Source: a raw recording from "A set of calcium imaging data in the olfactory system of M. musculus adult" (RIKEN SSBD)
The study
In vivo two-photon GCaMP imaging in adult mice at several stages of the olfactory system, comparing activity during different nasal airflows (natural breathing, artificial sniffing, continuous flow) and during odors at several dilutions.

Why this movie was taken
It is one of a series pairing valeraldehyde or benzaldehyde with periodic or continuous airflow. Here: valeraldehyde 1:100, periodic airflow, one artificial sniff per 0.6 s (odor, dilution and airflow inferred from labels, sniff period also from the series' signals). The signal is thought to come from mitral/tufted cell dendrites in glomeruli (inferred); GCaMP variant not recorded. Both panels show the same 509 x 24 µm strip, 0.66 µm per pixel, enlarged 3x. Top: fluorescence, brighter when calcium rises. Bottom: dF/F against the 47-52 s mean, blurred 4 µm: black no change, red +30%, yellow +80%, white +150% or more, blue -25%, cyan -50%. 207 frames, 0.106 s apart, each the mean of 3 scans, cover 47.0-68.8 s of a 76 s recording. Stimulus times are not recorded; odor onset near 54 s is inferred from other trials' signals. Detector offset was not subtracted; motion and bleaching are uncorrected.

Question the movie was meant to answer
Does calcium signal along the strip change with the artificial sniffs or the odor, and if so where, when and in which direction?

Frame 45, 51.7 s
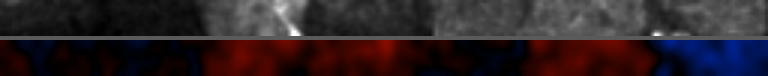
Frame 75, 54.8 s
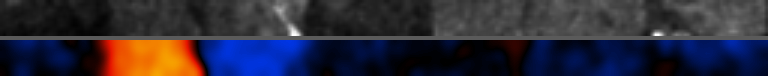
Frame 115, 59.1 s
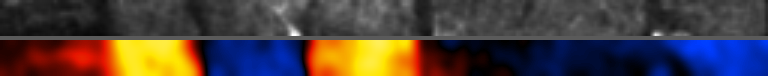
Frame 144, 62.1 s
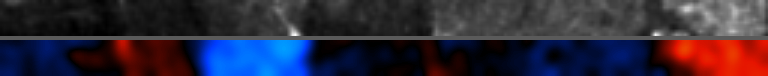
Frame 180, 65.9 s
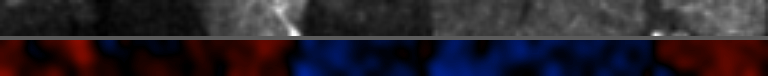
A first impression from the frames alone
A small structure in the gap is excited by odor while the far-right glomerulus next to it loses its sniff-driven rise. Seen: a compact positive spot appears beside the bright punctum at 55.0 s and recurs in nearly every sampled odor peak through 60.7 s. It is absent in the trough at 59.1 s and mostly gone after 61.3 s. The neighbouring far-right glomerulus is near or below its mean in most of those frames. Inference: its sniff-modulated rise resembles the valeraldehyde responders rather than its neighbour. It could be a juxtaglomerular (periglomerular, short-axon or external tufted) cell or a dendrite in passing. If it is inhibitory it would be a candidate source of far-right suppression, but the movie cannot identify it. Small motion at a bright punctum can also make a false dF/F spot.

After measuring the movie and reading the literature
Valeraldehyde excites a small body beside suppressed glomerulus
A small bright structure in the gap next to a smell-processing unit brightens in all four trials with one odor, and in neither of two trials with another odor beyond a brief start, while the unit beside it is dimmed in the sniffing trials; the signal looks real, but nothing shows that the structure causes the dimming.

What cannot be settled here comes first: the structure's identity, its parent glomerulus and any effect on its neighbour are untested, and depth motion cannot be measured.

In the dark gap beside the far-right glomerulus two small structures show at the bottom edge of the strip: a bright punctum and, right of it, a dimmer body about 15 um wide, cut off by the edge. The first reader's positive spot is this second body brightening.

In the main movie it rises by 25% during odor, against a baseline frame SD of 8%, falls to baseline in the trough at 59.1 s and is mostly gone by 61.3 s. Its rise exceeds every pre-odor cycle in 9 of 9 odor cycles in each of 4 of 4 valeraldehyde trials. In both benzaldehyde trials there is only a brief onset rise (1 and 2 of 9 cycles), then a fall. That fall grows after the odor and may include drift, so inhibition is not shown.

Motion is the obvious artefact. In the main movie a vertical shift would brighten the punctum at least as much, but it changes by -3%; the body is +24% in motion-matched frames and after realignment, and a window that tolerates sideways shift still rises by 11 to 26% in all four valeraldehyde trials. Trial 44 does show paired lobes from displacement and is the weakest repeat. The display blur did not create the spot, because the values come from the fluorescence panel.

Locking to the responders (r = 0.92) is less telling than it looks: dark gap pixels reach 0.59-0.66. The body's sniff amplitude does grow during odor while the gap's shrinks.

Far-right is reduced, not silenced. After one normal odor cycle its peaks drop from +33 to +47% to -10 to +11%, and its swing from 0.70 to 0.42.

A role for the body in that reduction is unsupported. With benzaldehyde and periodic airflow (one trial) far-right's swing falls from 0.30 to 0.05 without a sustained rise of the body. The continuous-airflow trials are neutral, as there was no rhythm to lose. That the body rises first says little, since all responders do. If the label is confined to mitral/tufted cells, as inferred, an inhibitory interneuron would not be visible.

The nearest paper opened, PMC3578271, reports 8.5% of excited juxtaglomerular cells within 20 um of an inhibited glomerulus, leaves their role open, and describes cells switching sign with odorant. What remains new is one example seen sniff by sniff. The parent paper was not found.

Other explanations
MOTION beside a bright punctum: about 0.07 for the main movie, higher for trial 44 alone, where the paired lobes that the first reader named as refuting are present. Against: in the main movie a vertical shift giving +19% body would give +27% punctum, observed +25% and -3%; the rise survives realignment and the wide window in 4 of 4. z motion is untested.
SCATTERED LIGHT from bright responders: about 0.04. Against: dark gap pixels do not rise; in benzaldehyde the much nearer pair glomerulus brightens and the body dims, although pixels above the punctum do rise there by 0.02-0.03.
TIP OF A RESPONDING GLOMERULUS or dendrite bundle below the strip: about 0.3, not excluded.
INHIBITORY CELL that suppresses far-right: about 0.04. For: its rise precedes the first weakened far-right peak. Against: all responders also precede it; in benzaldehyde/periodic (1 of 1) far-right swing falls from 0.30 to 0.05 without a sustained body rise, so the body is not needed there. Valeraldehyde/continuous (2 trials) is neutral: there was no airflow rhythm to lose (swing 0.04-0.05 before odor), and far-right's return to baseline after its onset transient could itself be suppression. Under the inferred mitral/tufted label an interneuron would not be visible.

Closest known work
NEAREST: PMC3578271 (opened at passages). Same: juxtaglomerular cells excited by odor; 8.5% of excited cells lay within 20 um of INHIBITED glomeruli, and the authors left open whether these drive that inhibition or belong to a nearby active glomerulus; some inhibited cells changed from excited to inhibited when the odorant changed. Differs: synthetic dyes and cell mapping. LEFT AS NEW: only one further example, seen sniff by sniff in GCaMP under periodic and continuous airflow.
PMC6597857 (opened at passages). Same: inhalation-linked GCaMP responses of periglomerular and superficial tufted somata beside glomeruli under artificial inhalation; suppression rare. Differs: 0.25 Hz, genetically identified cells.
PMC6397951 (opened at passages). Onset timing of juxtaglomerular cells. Differs: no suppressed neighbouring glomerulus in the passages read.
PMC11908152 (opened at passages). Excitation and suppression of mitral/tufted glomeruli grow together. Differs: no cell beside the glomerulus in the passages read.
PMC4219419 (abstract only). Odor responses of mitral, tufted and glomerular interneurons at cell resolution.

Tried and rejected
Motion-only explanation: gradient fits, motion-matched frames, realignment and a shift-tolerant window; rejected for the main movie, less clean for 44 and 45. Glow from responders: rejected from gap pixels. Sniff correlation as proof of responder identity: withdrawn, since gap pixels correlate too. 'Far-right loses most of its sniff response' and 'opposite sign for the two odors': narrowed. Continuous-airflow trials as evidence against a role in suppression: withdrawn as neutral. Fixed ROI across trials: replaced by hand-placed ROIs because the strip shifts between trials. Onset order as a causal test: uninformative.
DISPLAY AND AVERAGING: the 4 um blur of the dF/F panel could make a spot look rounder but did not create it, since all values come from the lightly smoothed fluorescence panel with gamma undone; clipped body pixels are 0 to 0.8%. Averaging 3 scans limits timing to 0.1 s. Threefold enlargement means few independent pixels. Offset was not subtracted, so percentages are probably underestimates. The strip's crop hides most of the structure.

